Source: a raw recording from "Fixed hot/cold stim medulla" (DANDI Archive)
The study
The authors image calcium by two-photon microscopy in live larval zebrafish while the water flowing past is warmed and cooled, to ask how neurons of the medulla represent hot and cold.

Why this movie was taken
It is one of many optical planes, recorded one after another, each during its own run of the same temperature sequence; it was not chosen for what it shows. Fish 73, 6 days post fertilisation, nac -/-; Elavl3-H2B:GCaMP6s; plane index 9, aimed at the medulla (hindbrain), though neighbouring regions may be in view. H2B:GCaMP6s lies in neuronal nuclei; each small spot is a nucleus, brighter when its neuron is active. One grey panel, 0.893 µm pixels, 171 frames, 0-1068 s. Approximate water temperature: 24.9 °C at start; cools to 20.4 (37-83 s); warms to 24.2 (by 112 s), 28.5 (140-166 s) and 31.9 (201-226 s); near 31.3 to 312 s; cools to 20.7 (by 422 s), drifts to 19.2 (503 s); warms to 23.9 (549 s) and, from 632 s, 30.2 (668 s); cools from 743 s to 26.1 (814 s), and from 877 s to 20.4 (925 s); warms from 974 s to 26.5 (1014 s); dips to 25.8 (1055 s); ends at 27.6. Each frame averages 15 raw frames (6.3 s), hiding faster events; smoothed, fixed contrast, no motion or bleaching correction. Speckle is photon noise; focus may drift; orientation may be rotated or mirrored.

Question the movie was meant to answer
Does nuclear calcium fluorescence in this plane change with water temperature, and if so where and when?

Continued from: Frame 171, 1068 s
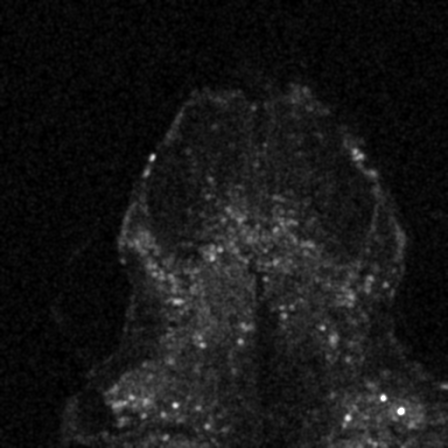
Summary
In larval zebrafish, skin thermosensory input reaches hindbrain circuits that can represent temperature, its rate of change or motor state. H2B:GCaMP6s reports that activity slowly, through nuclear calcium. Here cooling repeatedly recruited scattered neurons in the midline columns, lateral strings and both broad clusters. About 145 of 464 detected nuclei brightened in all three coolings to near 20 °C, peaking at 75-82, 408-421 and 917-930 s. Cooling from 30.8 to 26.1 °C at about two-thirds of the fastest rate gave only about a quarter of the largest gain, so most cells need water below about 25 °C as well as falling temperature. When fast cooling ended, the clusters and many lateral cells dimmed, while midline groups beside the neuropil held calcium longer (440-509 s and 930-974 s). Most signal collapsed once rewarming began, while the water was still at 20-22 °C. Hot plateaus brought no broad response. The brain also drifted in depth as temperature changed and jumped briefly at 132 and 1005 s, with smaller shifts near 540 and 829 s. By 1068 s most neurons were dim again, apart from a few bright cluster nuclei.

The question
Yes for cooling; not clearly for heat. Nuclear calcium rises with cooling in this plane: many nuclei brighten together by 75, 383-408 and 905-917 s, weakly by 798 s, while neighbours stay dim, and the same nuclei return each time. Three neighbouring planes of this fish and a sharply focused plane of another fish peak at nearly the same times, so focus drift in this recording is not the main cause. The response depends on direction as well as temperature, since water at 20-22 °C recruits cells while cooling and loses them while rewarming. No reliable response to hot water appears. The bright clusters at 132 s came while the water was steady near 24.4 °C and probably reflect movement. A few cluster nuclei brighten at 528-540 and again at 993-999 s, as the water rewarms through about 22-23 °C; they are the only repeated warming, or end-of-cold, candidates. The movie cannot tell direct thermal drive from arousal or attempted swimming.

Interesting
1. Midline groups beside the neuropil outlast other cold-recruited neurons in both deep cold holds, keeping roughly three-quarters of their gain when the clusters keep a quarter to two-thirds. They could integrate cooling into a persistent cold state, though slow calcium clearance could explain it. Moderate confidence; volumetric imaging with a cytosolic indicator during long cold steps would test this.

2. Two lateral nuclei on opposite sides of the cleft switch on early in cooling whatever the starting point: near 23 °C in the first cooling, near 28-29 °C from heat (346-352 and 772-779 s), and again by 879 s. One fades within about 20 s of the end of both fast coolings to deep cold. They behave like cooling-rate neurons. Moderate confidence, since depth shifts can accompany their onset; equal cooling steps at different rates and starting temperatures would test it.

3. The brief jumps at 132 and 1005 s resemble each other, but one came in steady water and the other during fast warming, so swim attempts explain them better than thermal expansion. Moderate to low confidence; tail-nerve recordings, paralysis and a calcium-insensitive nuclear marker would separate movement from firing. Spots along the tissue edge should not serve as focus landmarks, because similar spots also brighten on cooling in other planes and in another fish.

